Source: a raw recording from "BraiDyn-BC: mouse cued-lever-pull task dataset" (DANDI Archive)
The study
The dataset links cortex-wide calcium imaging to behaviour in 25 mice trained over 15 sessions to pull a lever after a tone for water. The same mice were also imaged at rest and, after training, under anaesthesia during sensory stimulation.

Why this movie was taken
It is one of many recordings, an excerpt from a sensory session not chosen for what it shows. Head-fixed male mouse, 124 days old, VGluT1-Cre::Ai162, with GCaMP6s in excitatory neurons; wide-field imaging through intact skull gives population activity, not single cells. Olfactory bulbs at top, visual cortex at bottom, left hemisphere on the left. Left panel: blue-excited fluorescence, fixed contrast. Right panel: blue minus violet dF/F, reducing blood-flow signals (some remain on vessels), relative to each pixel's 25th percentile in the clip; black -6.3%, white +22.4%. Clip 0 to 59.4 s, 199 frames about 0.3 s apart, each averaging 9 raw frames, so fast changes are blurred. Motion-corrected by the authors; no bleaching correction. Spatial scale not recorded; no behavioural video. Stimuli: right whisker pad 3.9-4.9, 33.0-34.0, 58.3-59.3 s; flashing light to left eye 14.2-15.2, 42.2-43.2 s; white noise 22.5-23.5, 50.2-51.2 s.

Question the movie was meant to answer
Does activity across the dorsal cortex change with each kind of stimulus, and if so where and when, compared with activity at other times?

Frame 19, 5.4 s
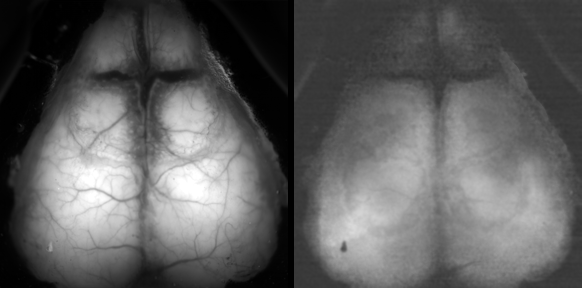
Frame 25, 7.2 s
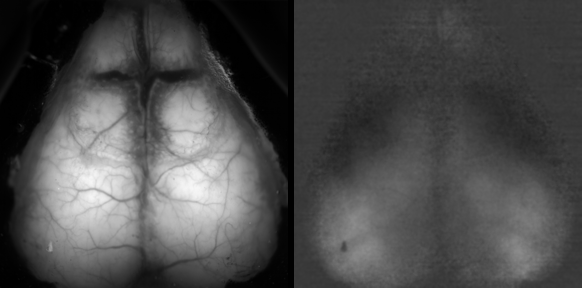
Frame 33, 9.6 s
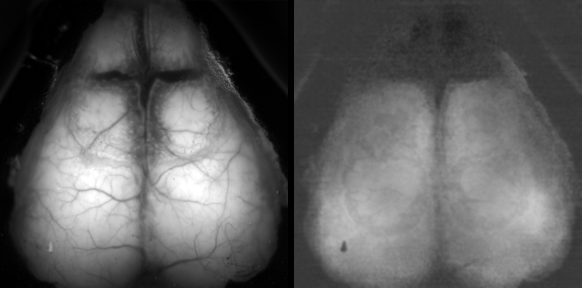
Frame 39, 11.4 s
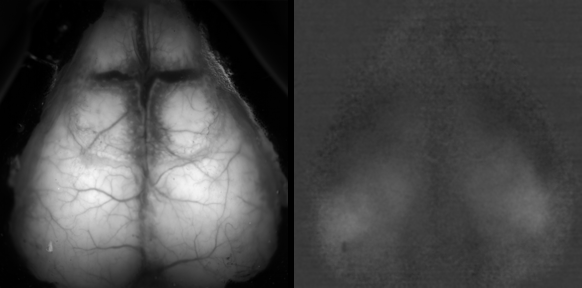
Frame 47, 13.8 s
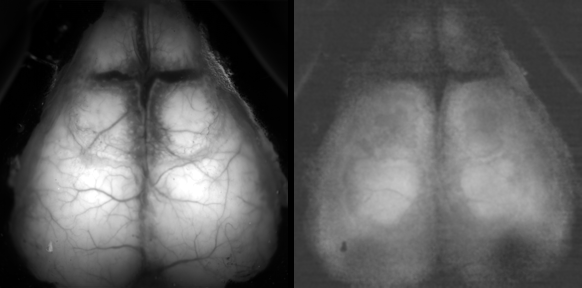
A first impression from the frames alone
A recurring second activity pattern couples frontal-lateral and visual cortex while the somatosensory core is silent. Seen: at 1.5, 16.8 and 18.6 s, and more weakly at 35.4 and 54.3 s, frontal-lateral bands are active together with visual areas while the cortex between them is at or below reference. At 35.4 and 54.3 s the visual part is mainly on the right. This is nearly the complement of the pattern at 13.5 s, when the central patches dominate and visual cortex is low. The notes describe these as waves that end frontally, but the repeated co-activity of two distant territories suggests a distinct network mode. Inference: long-range frontal-visual connections, shared higher-order thalamic drive, or two unrelated areas escaping the same down state. It does not need a flash, which matters when interpreting visual activity as evoked.

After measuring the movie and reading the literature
Front-side and visual cortex overlap, link unproven
In an anaesthetised mouse, the front-side strips of cortex and the visual cortex were once clearly active together while the cortex between them was quiet, but across one-minute clips from three mice such overlaps were no commoner than chance, so a special network linking them is not shown, although rare or weak links could be missed.

The first reader saw frontal-lateral strips and visual cortex active together over a quiet core, and proposed a recurring network mode. Of five named frames, two (one episode, 15.9-18.6 s) fit clearly: the strips reach about 13% and visual cortex 5-10% with the core near baseline. At 1.5 s the visual part is two small spots. At 35.4 and 54.3 s it is weak and right-sided at best. Uncorrected fluorescence shows the main event too, so blood-flow subtraction did not make it.

The main limit comes first. In a simulation adding five shared events to each clip, my correlation test found coupling in only 15-33% of runs at 3% amplitude and 25-67% at 5% in the anaesthetised clips. A rare mode could therefore escape. What the data speak against is frequent, strong coupling: joint frames do not exceed chance in 4 of 4 anaesthetised clips from three mice (10 vs 9.8, 10 vs 12.9, 8 vs 5.2, 1 vs 1.5). With the core removed, frontal-visual correlation is -0.11 to -0.23, and within the null in 8 of 8 hemispheres. Each area is also active without the other.

Some measurements point the other way. In the main clip two of six factorisation ranks give a frontal component with partial visual weight, clustering groups some joint frames here and in another mouse, and both areas rise together at 15.6-16.8 s. Raw frame-to-frame changes correlate positively, and visual cortex is over core more often when frontal cortex is (45% vs 24%), though both measures include shared core activity.

The cause of the quiet core is untested. A strong core wave preceded the two clearest events by 1.8 and 2.7 s, as a refractory trough would predict, but across all eight joint onsets there is no such tendency. Nor is 'it does not need a flash' secure: both clear events follow a left-eye flash. Yet only 2 of 7 flashes did so (0.47 expected, p = 0.066, post hoc).

The nearest opened paper, PMC5401891, reports recurring anaesthesia wave motifs, one led by visual and secondary motor cortex. PMC9722264 shows that sensory responses depend on time since the last slow wave. In passages read, the source paper has only trial-averaged sensory maps.

Clips last a minute, frames average nine raw images, and regions were placed by hand. Sequential activity may look simultaneous. I conclude that the image is real in one clear episode here and one in another mouse; the most economical account is occasional overlap of two separable slow-wave territories. The network mode is not supported, and not fully excluded.

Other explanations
Distinct recurring FL-visual mode (first reader), about 12%. For: two clear events in two mice, parts rising together in one; partial shared components in the main clip. Against: no excess in 4 of 4 anaesthetised clips, low power noted.

Flash-related event, about 20% as a contributor to the two clear events. For: both follow a left-eye flash (main 14.2-15.2 s then 15.9-18.6 s; rec_16130755 3.8-4.8 s then 5.4-7.2 s). Right-minus-left visual signal rose 5.4% after the first main flash. Against: only 2 of 7 flashes; random flash times give 0.47 on average, p = 0.066, chosen after seeing the events. In rec_16130755 the right-minus-left change was only 0.7%.

Refractory core: not shown, against in the wider count. The core had peaked at 13.2% 1.8 s before the main event and at 18.0% 2.7 s before the rec_16130755 event. Over all 8 joint onsets, however, the preceding core maximum ranks 0.42, 0.77, 0.01, 0.11, 0.17, 0.90, 0.54, 0.78 among other low-core frames: no general tendency.

Haemodynamic or correction artefact, about 2%. Same in uncorrected blue.

Frontally ending travelling wave, about 15% as part of the sequence. Fits 1.2-1.8 s, when the core fades before the FL bands; does not fit 15.3-16.8 s, when FL and VIS rise from low. 0.3 s sampling cannot decide.

Long-range connections or thalamic drive: untested.

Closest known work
Nearest: PMC5401891 (Shimaoka 2017; opened, passages). Same: cortex-wide anaesthesia waves clustered into recurring motifs, including one propagating from visual and secondary motor cortex to primary motor cortex. Differs: voltage imaging, barbiturate, only waves covering at least 50% of the area, window missing very lateral and frontal cortex. Left as new: a low-core FL-plus-visual snapshot in calcium under a different anaesthetic, in two clear events only.

PMC9722264 (Schwalm 2022; opened, passages). Same: mesoscale calcium imaging, slow waves, sensory responses varying with time since the last spontaneous wave. Differs: isoflurane or medetomidine alone; no FL-visual pattern in passages read.

PMC5328594 (opened, passages). Diverse spontaneous cortical motifs in anaesthetised and awake GCaMP mice, largely following intracortical projections; maps triggered on single-neuron spikes.

PMC7835516 (abstract only). Local asynchrony in burst suppression, rats.

Kuroki 2018: not found in search, not read.

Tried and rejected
- FL-seed map after global regression: posterior and visual cortex negative; biased towards negative.
- NMF at rank 5 and ranks 3-8; k-means with 6 clusters: mostly separate, exceptions listed under 'against'. At rank 5 the awake rest movie gave a mixed frontal plus right-visual component; it did not meet the low-core criterion of a check.
- Lag search +/-2.4 s: FL-VIS peaks at or within 0.3 s of zero, with lower r than FL-core or VIS-core.
- Wider visual grid for small foci: VIS over core bilaterally in 5 of 19 FL events in four anaesthetised clips, two of them one episode.
- My first explanation, a post-wave refractory core, fitted the 2 clearest events but not all 8 onsets; withdrawn as a general cause.
- Positive control: left-right coupling is recovered easily (FL 0.99, VIS 0.80 after global regression). The harder injected-event control shows low power.

